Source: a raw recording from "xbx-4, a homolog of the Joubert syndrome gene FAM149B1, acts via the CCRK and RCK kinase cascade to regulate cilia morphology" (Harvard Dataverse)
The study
The authors examine XBX-4, the worm homolog of the Joubert syndrome protein FAM149B1, in sensory cilia of wild-type worms and of dyf-18 mutants (DYF-18 is the worm CCRK kinase). The deposit holds time-lapse movies of amphid, phasmid and AWA cilia, with kymographs and particle velocity measurements.

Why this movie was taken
It is one of many recordings made to look for and measure movement of tagged XBX-4 in cilia. All deposited recordings are included, also those filed as not moving or discarded, so movement should not be assumed. This one shows the head of a live dyf-18 mutant at the amphid sensory cilia. Grey is GFP::XBX-4 from the xbx-4 promoter (inferred from the file name); dendrites and autofluorescence may also appear. It is a single plane: 350 frames, 0.301 s apart, 0 to 105.0 s, 0.133 µm per pixel, 512 x 512 pixels. No stimulus is recorded; age, immobilisation and orientation are unknown. Frames are lightly smoothed, with fixed contrast, gamma 0.5 (brightest spots may clip) and no bleach correction. The stack was probably motion-aligned, so shifting black borders and whole-image jumps or rotations can be artefacts.

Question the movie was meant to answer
Where is GFP::XBX-4 in dyf-18 mutant amphid cilia, and does any of it move along them?

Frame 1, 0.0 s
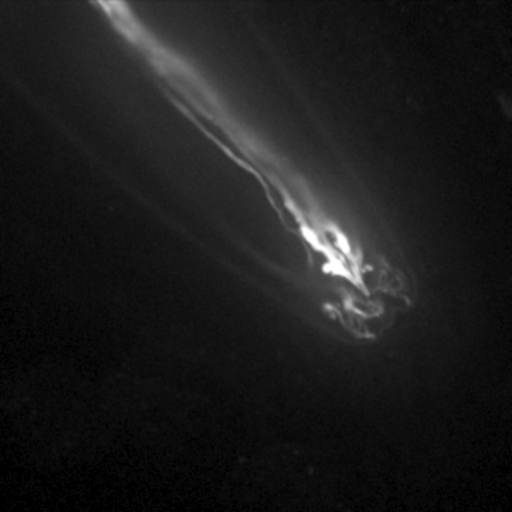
Amphid sensory neurons reach the worm's nose through long dendrites, each ending in cilia that, for many of them, converge in a channel built by sheath and socket glia. In such cilia, kinesin-II and OSM-3 normally carry intraflagellar transport (IFT) trains outward from the base and dynein brings them back. DYF-18, a CCRK-type kinase, is known from other work to act with the MAK-type kinase DYF-5 in limiting cilium length and regulating IFT. The experiment asks where XBX-4 sits without DYF-18, and whether any travels like IFT cargo.

At the start, the neurons carry GFP::XBX-4 along a dendrite bundle, but it is far more concentrated near the nose, in irregular swellings that taper into a narrow point. The swellings are probably distal dendrite endings and ciliary bases, and the point the cilia converging in the channel. The bulges and loop may reflect misshapen cilia or protein build-up in the mutant, though overlapping cells in one plane could contribute, and clipping hides detail inside them. The contralateral bundle is probably the faint, defocused strand alongside. Curled strands around the mouth may be lip cuticle autofluorescence or other endings. One frame cannot separate moving from stationary protein.

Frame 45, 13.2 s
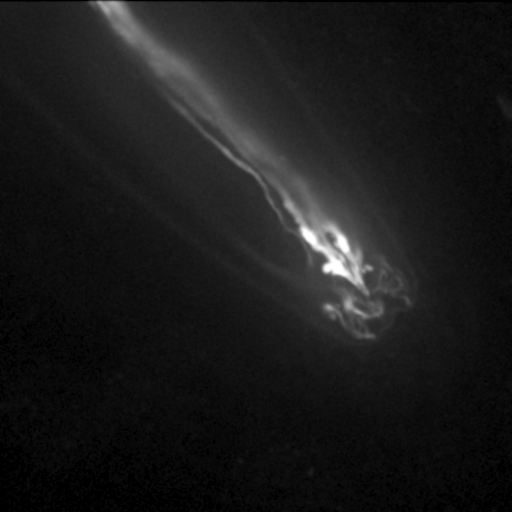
The amphid neurons hold nearly all their GFP::XBX-4 in the same places over these 13 s: the swellings, the loop and the tapering ciliary point keep their outlines, and nothing travels along the dendrites. Most of the protein near the ciliary bases therefore looks like a standing pool, whether bound there or exchanging in balance.

A small part seems to move within the cilia. From about 3 to 11 s a faint patch, only a few percent brighter than its surroundings, advances 2 to 3 µm along the converging cilia toward the tip at about 0.3 to 0.4 µm/s. It is faint enough that residual head motion could contribute. If real, it is slower than wild-type IFT, which runs at about 0.75 µm/s in the middle segment and 1.2 µm/s in the distal segment, and slower than kinesin-II alone at about 0.5 µm/s [PMC3112216]. No track at full IFT speed appears. XBX-4 may ride trains only briefly, or move by another slow process.

The dendrites and the fine strands around the mouth dim slightly without matching gain elsewhere, so photobleaching, perhaps with a slight focus change, is likelier than XBX-4 leaving these compartments.

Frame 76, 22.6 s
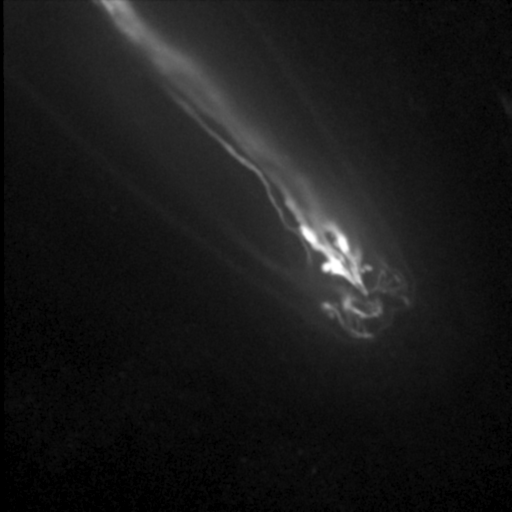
The amphid neurons keep their main GFP::XBX-4 pools for another 9 s: the swellings, the loop and the tapering ciliary point hold their shapes. Within the converging cilia, though, a faint patch again advances toward the tip, from about 12 to 21 s, covering 2 to 3 µm at about 0.3 µm/s. The head lies still for most of this run, which makes a motion artefact less likely, although the patch exceeds its surroundings by only a few percent. XBX-4 therefore probably makes slow tipward trips while most of it stays in the standing pool, which could be bound or in balanced exchange.

The dendrites carry no procession of moving puncta. The thin dendrite beside the main bundle has slightly brighter stretches that keep their places, as varicosities, bends or anchored protein would, on top of a more even signal that would fit soluble XBX-4 or many small carriers. A carrier at wild-type IFT speed only a few percent brighter than this dendrite should have left a track, so any such traffic is fainter than that.

The slight dimming continues in dendrites and mouth strands, and the saturated cores of the swellings are smaller, which favours bleaching over a transfer of XBX-4 into the bases.

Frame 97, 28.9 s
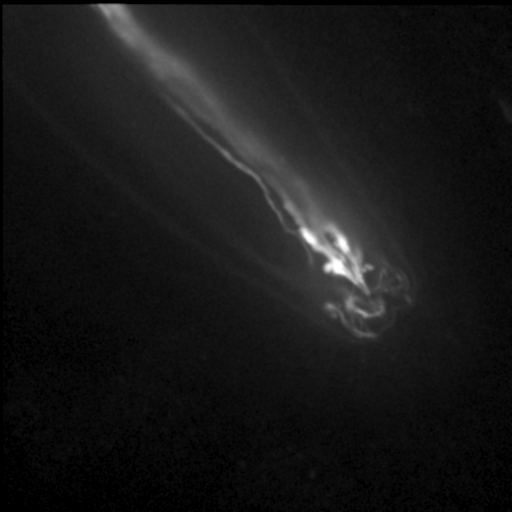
The amphid neurons show no lasting redistribution of GFP::XBX-4. The swellings, loop and converging ciliary point persist, and over these 6 s no clear patch follows the earlier slow advances toward the ciliary tip. Nothing moves along the thin dendrite. Nearly 30 s of stable outlines strengthens the case for a large pool retained near the ciliary bases, although balanced exchange or small transported amounts could be hidden within it.

The thin dendrite and mouth strands shift by a fraction of a micrometre in opposite directions about the swellings. That pattern fits a slight turn of the head or an alignment rotation, rather than neurite growth or transport.

The dendrites and swellings fade slightly together, with no compensating gain nearby, so bleaching remains likelier than net XBX-4 export. Whether losing DYF-18 causes this retention cannot be judged without the wild type.

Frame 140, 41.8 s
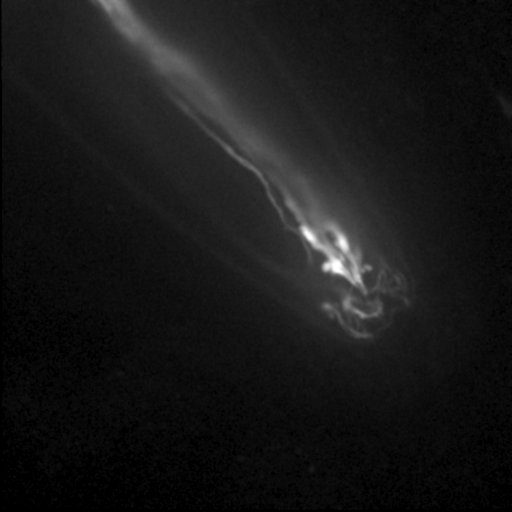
The amphid neurons keep GFP::XBX-4 in the same standing pools for another 13 s. The swellings, the loop with its dim centre and the ciliary point all persist, and no patch separates from them or travels along the cilia or the thin dendrite. A loop that holds its form for over 40 s is better explained by lasting anatomy, such as a bent ending or overlapping cells, than by passing cargo. Any XBX-4 moving by IFT is too sparse, too brief or too well hidden in the bright pool to follow here.

Dendrites, mouth strands and swellings continue to fade gradually, as bleaching predicts. Because illumination presumably bleaches all compartments at once, this shared fading cannot tell bound XBX-4 from protein exchanging with the dendrite; recovery after local bleaching could.

The dendrite and mouth strands again shift about half a micrometre in opposite directions, most simply a small rotation of the head or of the aligned image.

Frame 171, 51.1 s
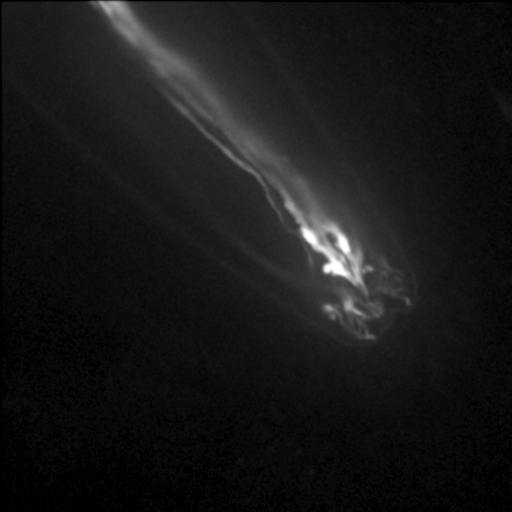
The worm's head most likely shifts slightly along the optical axis here, bringing a different layer of amphid endings into focus, rather than XBX-4 being redistributed. From about 49 to 50 s, the hazy dendrite bundle resolves into separate strands and the swellings brighten together. Over the same second or so the thin dendrite fades near its distal end, the ring of strands around the mouth gives way to a different set, and the faint strand alongside becomes clearer. Transport would not alter separate structures this way so quickly. The brightening is therefore not evidence of XBX-4 delivery to the ciliary bases.

The swellings, loop and ciliary point stay in place, so the standing pool persists, and no patch can be followed along a cilium through the focus change. The dendrite just behind the nearest swelling bears small bulges, present from the start but now sharper, which could be varicosities or local XBX-4 accumulations. A tiny spot also comes faintly into view beside the bundle and stays put.

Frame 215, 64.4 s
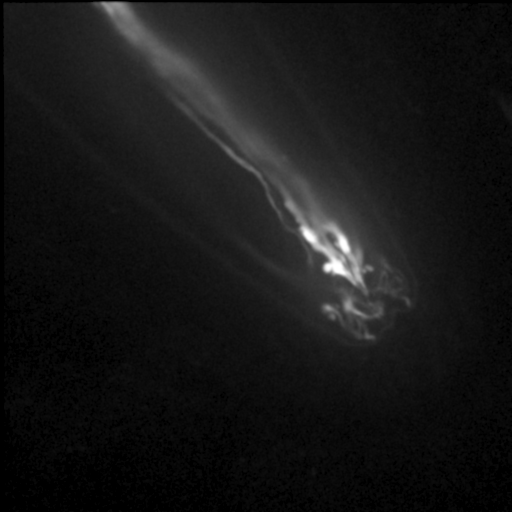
The amphid neurons hold GFP::XBX-4 in the same standing pools, while the head or focal plane seems to drift partly back toward its earlier depth. Over several seconds the main dendrite bundle becomes hazier and about a quarter dimmer, while the distal end of the thin dendrite keeps its brightness and a curved strand reappears at the mouth. These unequal changes in separate structures fit a depth shift better than XBX-4 moving between them, and this partial reversal supports the focus explanation for the brightening near 49 s.

The small bulges in the dendrite just behind the nearest swelling dim but keep the positions they have had since the start. They are therefore more likely varicosities or anchored XBX-4 than carriers in steady transit. The swellings, loop and ciliary point also stay put, and no clear patch can be followed along a cilium here. The slightly weaker signal in swellings and bundle probably combines bleaching with defocus, so it cannot be read as protein loss.

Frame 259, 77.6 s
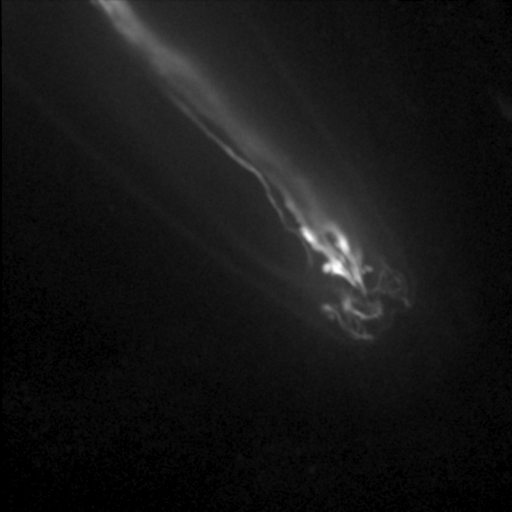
The amphid neurons still hold GFP::XBX-4 in the same swellings, loop and tapering ciliary point, and nothing moves along the thin dendrite over these 13 s. The pool near the ciliary bases has now kept its arrangement for almost 78 s. From about 74 s a faint patch again starts along the converging cilia toward the tip, at roughly 0.4 to 0.5 µm/s. It resembles the earlier slow advances, but the head turns slightly at the same time, so this one is less certain.

Swellings, dendrites and mouth strands fade together and gradually, as bleaching predicts, and the main bundle stays hazy, so some residual defocus probably adds to it. The fading has one benefit: fewer swelling cores clip, and the swelling nearest the ciliary point now separates into a brighter body and the small rounded knob outlined beside it since the start. The knob stays attached and does not advance, so it is more likely part of a misshapen ending, or a neighbouring ending, than departing cargo.

The bulges just behind the nearest swelling also keep their places, which supports varicosities or anchored protein. No track at wild-type IFT speed appears in the cilia, although fainter or sparser trains could escape notice.

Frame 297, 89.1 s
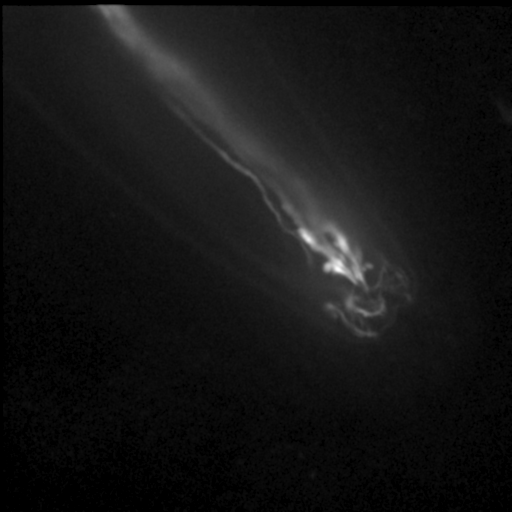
The amphid neurons keep their GFP::XBX-4 pools in place for another 11 s. The swellings, loop, attached knob and ciliary point persist. The faint patch that set out toward the ciliary tip a few seconds earlier can be followed to about 80 s, and no clear one succeeds it. The knob's unchanged place beside its swelling further supports a fixed part of an ending over departing cargo.

The thin dendrite also keeps its bends, and the faint process that continues from it past the nearest swelling toward the nose has been there since the start. This could be a branch or simply another ending crossing in projection; no XBX-4 visibly moves along it.

In the last 2 s the bundle and swellings shift one way and the mouth strands the other, while the strands' detail changes slightly. A small head turn or alignment rotation, perhaps with slight defocus, explains this better than transport. The dendrites and the bulges behind the nearest swelling are a little weaker but not displaced, consistent with continued bleaching and defocus rather than XBX-4 leaving.

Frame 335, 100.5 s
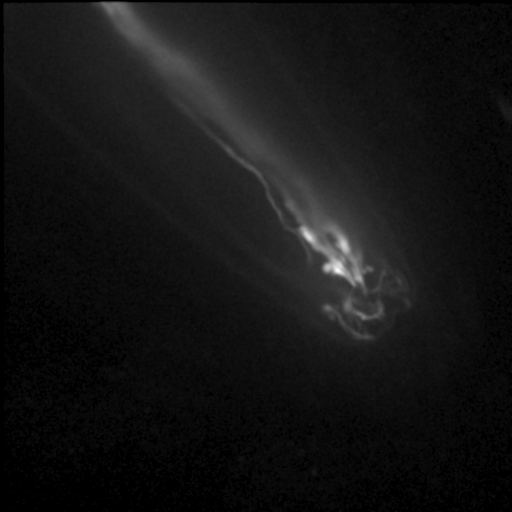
The amphid neurons end this interval with GFP::XBX-4 still in the same standing pools. The swellings, the loop with its dim centre, the attached knob and the ciliary point all persist after 100 s, and no clear patch can be followed along a cilium or dendrite here. The faint process continuing past the nearest swelling has stayed put since the start, so it is more likely a lasting branch or crossing ending than material in transit.

The thin dendrite and mouth strands again move about half a micrometre in opposite directions while the swellings hardly move, which fits another small head turn or alignment rotation. Gradual dimming continues without a compensating gain, as bleaching predicts.

So far, XBX-4 is concentrated near the probable ciliary bases in this dyf-18 mutant without visible net redistribution. What movement there is seems slow and tipward within the cilia, in faint patches seen clearly only early on and less surely near 74 to 80 s, while wild-type IFT-speed tracks are absent down to a contrast of a few percent. Only wild type can show what losing DYF-18 changes.

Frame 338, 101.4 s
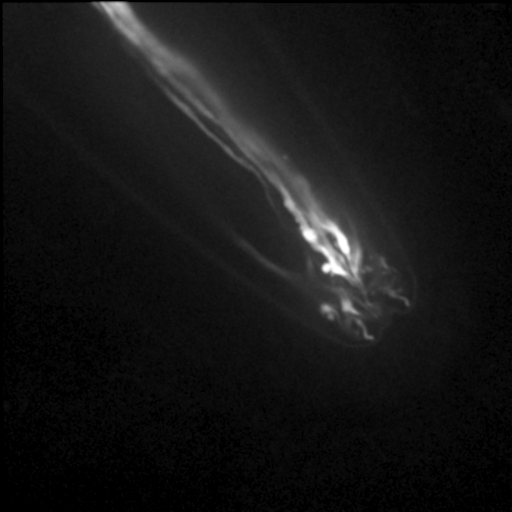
The worm's head most likely moves along the optical axis again, bringing deeper or shallower amphid endings into focus within about a second. The main bundle resolves into separate dendrites and the swellings brighten as the distal thin dendrite fades, the ring at the mouth gives way to other strands, and a process on the opposite side appears. IFT at wild-type speeds would carry XBX-4 only about 1 µm in this time, so it cannot explain such widespread, simultaneous changes.

The bulges and knob reappear sharply in their old places, supporting fixed varicosities or anchored protein. The bundle regains the brightness it had at the start, so defocus as well as bleaching must have dimmed it. The loop's sides now look like unequal neighbouring strands, favouring overlapping endings, though a bent one remains possible. The thin dendrite and its faint continuation fade together, so they probably share a depth separate from the swelling. The tiny spot beside the bundle, faintly visible after the focus shift near 49 s, returns in the same place and shows no travel, so it is not a moving carrier.

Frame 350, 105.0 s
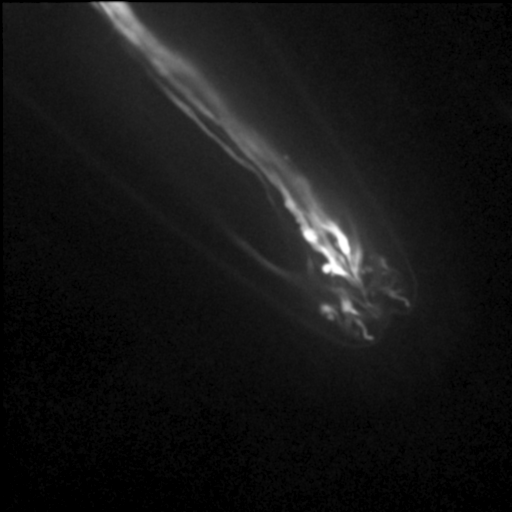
The amphid neurons hold GFP::XBX-4 in the same places through these last 3.6 s. The swellings, knob, bulges and ciliary point stay put, and the new focal depth persists, so the jump just before was more than a brief twitch of the head. The process on the opposite side softens slightly, probably from small residual drift.

A train at wild-type speed would cross about 2.5 to 4.5 µm in this time, most of the ciliary point, yet no patch can be seen to do so. The slow tipward patches seen earlier would advance only about 1 µm, too little to judge here. The tiny spot beside the bundle also stays in place, so it looks anchored, or is autofluorescence, rather than a moving carrier.

Overall, this dyf-18 mutant keeps XBX-4 mainly in a standing pool near the probable ciliary bases, with weaker dendritic signal. A small fraction probably moves slowly toward the ciliary tips, at about 0.3 to 0.5 µm/s, well below wild-type IFT in the distal segment. Exchange hidden within the clipped pool remains possible, and any effect of losing DYF-18 needs the wild-type comparison.

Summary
Amphid neurons extend dendrites to the nose, where IFT normally builds and maintains their cilia. In this dyf-18 mutant, GFP::XBX-4 is concentrated in swellings that are probably distal dendrite endings and ciliary bases, with weaker signal along the dendrites and into the tapering point where cilia probably converge. This arrangement persists from 0 to 105.0 s. Within the converging cilia, a few faint patches advance slowly toward the tip, clearest at about 3 to 11 s and 12 to 21 s.

The largest changes come from the head or focal plane. Between 49 and 50 s, and again between 100.5 and 101.4 s, separate dendrites sharpen while the thin dendrite's end and the mouth ring fade. Similar mouth patterns recur at 0.0 and 64.4 s, and at 28.9 and 89.1 s, so the head seems to revisit similar depths. The neurons are dimmer at the later time in each pair, which supports bleaching, although defocus also contributed, since the bundle regains its starting brightness at 101.4 s. A constant pool could be bound XBX-4 or balanced exchange with the dendrite.

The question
The movie answers the location part fairly clearly. GFP::XBX-4 is strongest around the probable ciliary bases, weaker in dendrites, and present in the ciliary point (0.0, 64.4 and 105.0 s). Without a base or axoneme marker, the boundary between dendrite and cilium remains inferred.

Some of it probably does move. Followed through every frame, patches a few percent brighter than their surroundings run 2 to 3 µm toward the tip at about 0.3 to 0.4 µm/s, and slow tipward runs clearly outnumber backward ones along the best-resolved part of the ciliary point. A possible third run at 74 to 80 s coincides with a head turn. The runs are faint, and slight apparent motion in one mouth strand shows that residual head movement could mimic some of them. Wild-type IFT runs at about 0.75 µm/s in the middle segment and 1.2 µm/s in the distal segment [PMC3112216]; no tracks at those speeds appear in the thin dendrite or the unclipped cilia, though repeated patches of 3 to 6% contrast would have been detectable. Similar slow tipward tracks appear in another dyf-18 recording and in one wild-type recording of the same reporter, so slow movement does not obviously depend on DYF-18. So few animals cannot show subtler effects.

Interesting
1. The dendrite behind the nearest swelling bears bulges that keep the same places from the first frame and sharpen whenever focus does (0.0, 51.1, 105.0 s). They could be varicosities or anchored XBX-4. I am confident they stay put, but not of their cause. A membrane marker alongside GFP::XBX-4, in wild type and mutant, would distinguish these.

2. A rounded knob stays attached beside the swelling nearest the ciliary point (0.0, 64.4, 105.0 s). It could be a misshapen ending, local protein build-up, a neighbouring cell, or a bud from the ciliary base like the ectosomes known for ciliary membrane proteins [PMC8492061]. Confidence in any one is low. Single-neuron labelling with transition-zone and glial markers, or electron microscopy, would help.

3. XBX-4's tipward runs seem slower than IFT, and even than kinesin-II alone at about 0.5 µm/s [PMC3112216]. It may bind trains only intermittently or move by another process. Confidence is moderate that slow movement exists and low for its cause. Imaging XBX-4 together with an IFT protein in one cilium, and photobleaching the base, would test this.

4. At 105.0 s a thin, dim process continues beyond the bright ciliary point. It may be distal cilia holding little XBX-4, though defocus or another ending could look the same. Confidence is low. A z-stack with an axonemal tubulin marker would show whether XBX-4 thins out along the cilium.

